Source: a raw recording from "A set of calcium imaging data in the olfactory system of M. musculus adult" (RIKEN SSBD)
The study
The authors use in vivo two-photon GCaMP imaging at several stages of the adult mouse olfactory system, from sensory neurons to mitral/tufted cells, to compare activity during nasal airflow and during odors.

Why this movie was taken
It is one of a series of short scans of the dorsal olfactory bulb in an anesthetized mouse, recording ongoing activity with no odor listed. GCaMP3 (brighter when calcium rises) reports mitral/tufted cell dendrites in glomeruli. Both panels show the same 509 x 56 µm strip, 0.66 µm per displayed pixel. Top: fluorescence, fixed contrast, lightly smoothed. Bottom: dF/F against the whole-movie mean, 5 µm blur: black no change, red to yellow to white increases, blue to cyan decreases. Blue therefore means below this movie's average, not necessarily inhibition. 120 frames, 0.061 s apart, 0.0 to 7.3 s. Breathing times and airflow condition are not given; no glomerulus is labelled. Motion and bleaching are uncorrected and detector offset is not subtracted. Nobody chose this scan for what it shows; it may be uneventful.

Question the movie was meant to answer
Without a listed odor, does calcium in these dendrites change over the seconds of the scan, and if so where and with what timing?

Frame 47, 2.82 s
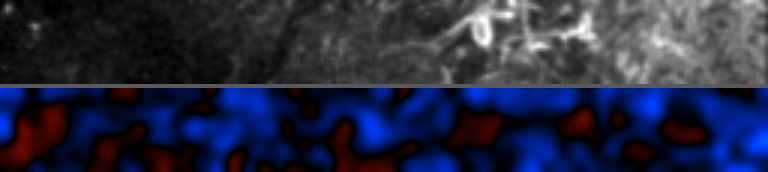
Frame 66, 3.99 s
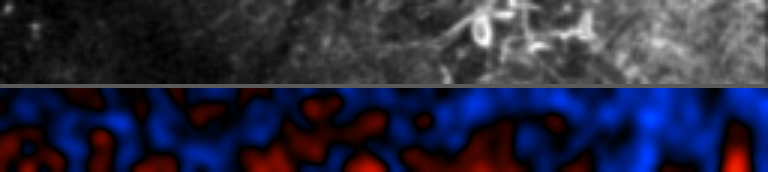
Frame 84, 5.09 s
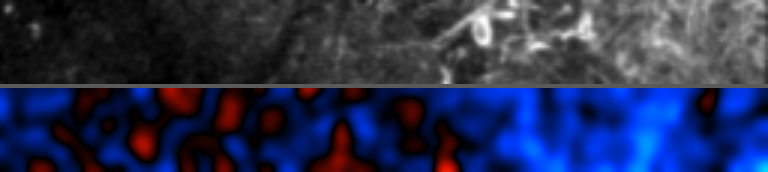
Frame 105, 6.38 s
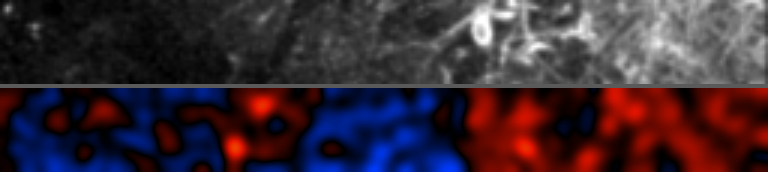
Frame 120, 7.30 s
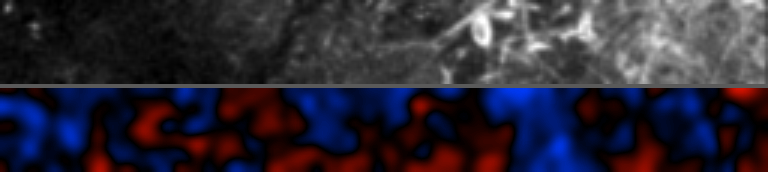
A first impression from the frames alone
A whole territory of dendrites raises its calcium signal once, alone and briefly, stopping at the gap. Seen: GCaMP3 signal rises across about 130 µm at 5.27 s, is strong at 5.40 s, still up at 5.58 s and gone by about 5.70 s. It ends sharply at the oblique gap, and the middle dendrites beside it stay near or below average. Texture is little changed. Known: dendrites of one glomerulus share receptor input and are coupled, so they can be active together. Inference: this is a spontaneous event in one glomerulus, or in the neuropil around it, without a listed odor. The size and border fit that. The end is abrupt for GCaMP3, so brief entry into the focal plane or a contribution from another process is not excluded.

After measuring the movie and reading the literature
Dendrite patch brightens twice, stopping at a gap
In one recording from an anesthetized mouse with no odor listed, a patch of olfactory-bulb dendrites about 110-125 µm long brightened for about 0.4 s, and less strongly once 3 s earlier, both times stopping at a dark gap; what caused it is untested.

Two tests went against the attractive reading and come first. If the gap divided two functional units, resting signals on its two sides should be unrelated. With both events removed they correlate at r=.46, no less than many pairs within the left side; my earlier opposite result was produced by subtracting the strip median, and is withdrawn. If only calcium changed, resting texture might be expected to persist. It is disturbed in the large event (.81 against .93±.01) and lowered in the smaller one (.86 against .93±.02). No calcium-insensitive channel, odor map or breathing trace exists to settle either point.

What is seen is solid for this one movie. A region 110-125 µm long left of the gap brightens in one frame at 5.28 s, peaks at 5.40 s and is down at 5.70 s. Its seven frames are the highest of 120. The rise falls away across about 8 µm at the gap in the gray panel, using a local baseline, so neither the 5 µm blur nor whole-movie averaging produced it. The strip does crop it: the rise is strongest at the upper edge and nearly absent in the lowest rows, so a whole territory is not shown.

It happened twice, not once. A similar footprint appears near 2.3 s (map correlation about .73, null maximum .57), and these two are the only large local peaks (.045 and .039, next .016). Nor is it wholly alone: small changes occur elsewhere, and at frame 94 all eight columns fall together, which sharpens the end.

The best explanation remains a brief shared calcium rise in a glomerulus-sized dendrite region, at about 65%. Steady landmarks and lateral position, near-normal texture on the right and a sharp edge favour it. Local axial movement is the main rival, at about 20%. One glomerulus is only a possibility: part of the region has its own rise near 3.1 s.

The tissue moves at 2.7 Hz, which I infer is breathing; one event then lasts about one cycle. The left region shows no rhythm above background, and two onsets cannot show locking. Three of three other movies have rhythmic bounded territories, but at most one has a comparable isolated rise, and none shows this field.

The source paper could not be read. The nearest paper opened, PMC7378796, already reports breathing-locked activity without odor; what is left is one example of two isolated events, of untested cause.

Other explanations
(1) Local axial movement, about 20%. For: resting texture is disturbed in the large event beyond all controls and lowered in the small one; single channel; repeated footprint is also expected of repeated movement. Against: right-hand texture near normal (.969 against .979±.005, though 2 SD low), landmarks and lateral position steady, edge within about 8 µm. Activation of previously dark or selected dendrites would also change texture; the fine-pattern test was inconclusive (split-half r=.29, null maximum .32). (2) Whole-strip light or motion step: cannot explain the rise (columns right of 288 px stay below .03, the left reaches .076), but about 60% likely to sharpen the end (8 of 8 columns fall at frame 94). (3) Chance maximum: under 5%; top of this movie's local scan and of quiet windows in 4 of 4 movies. (4) Out-of-focus signal from deeper or lateral dendrites, about 10-15%: dim area with few resolved processes; compatible with a calcium origin. (5) Fall too quick for GCaMP3: not decisive. Rhythmic territories in 3 of 3 other movies fall by .05-.07 in a frame, faster than here (-.04), but may contain motion.

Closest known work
Nearest: PMC7378796 (opened): breathing-locked calcium without odor in anesthetized mice; most sensory-neuron glomeruli, 67.5% of tufted and 17.8% of mitral cells. Same: odor-free activity in the same tissue. Differs: averages over inhalations, not single events. Left as new: only one example of a patch with two isolated events. PMC13116878 (opened): elements in a glomerulus share basal activity, with ongoing calcium fluctuations, partly airflow-driven; differs in awake mice, a ratiometric sensor and stable maps. PMC3610170 (opened): two-photon mitral/tufted signals confined to glomeruli and sniff-locked under anesthesia; mainly odor responses. PMC6597857 (opened): clean-air inhalation excites 9.5% of superficial tufted cells and 0 of 89 mitral cells. PMC3166066 (opened): bulb spontaneous firing persists after nerve block in rat; single units. PMC3257540 (opened): mitral/tufted mouse line, not informative here.

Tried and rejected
Processing as cause: the 5 µm blur cannot make a 110 µm region; the border is present in the lightly smoothed gray panel with a local baseline, so whole-movie averaging did not make it. Blur limits the edge to a few µm; 61 ms frames limit onset and offset to one frame; a 7.3 s excerpt cannot give a rate; the 56 µm strip cuts the region. Display offset changes amplitude 3-4 fold, not timing or border. Duplicate frames: none. Lateral motion: SD ≤0.1 px, event means ≤0.03 px. WITHDRAWN: resting decorrelation across the gap, contradicted by a check. WITHDRAWN: no rise right of 300 px in frames 87-91; small brief rises exist. Breathing rhythm in the left region: not found. Fine-pattern test: inconclusive.

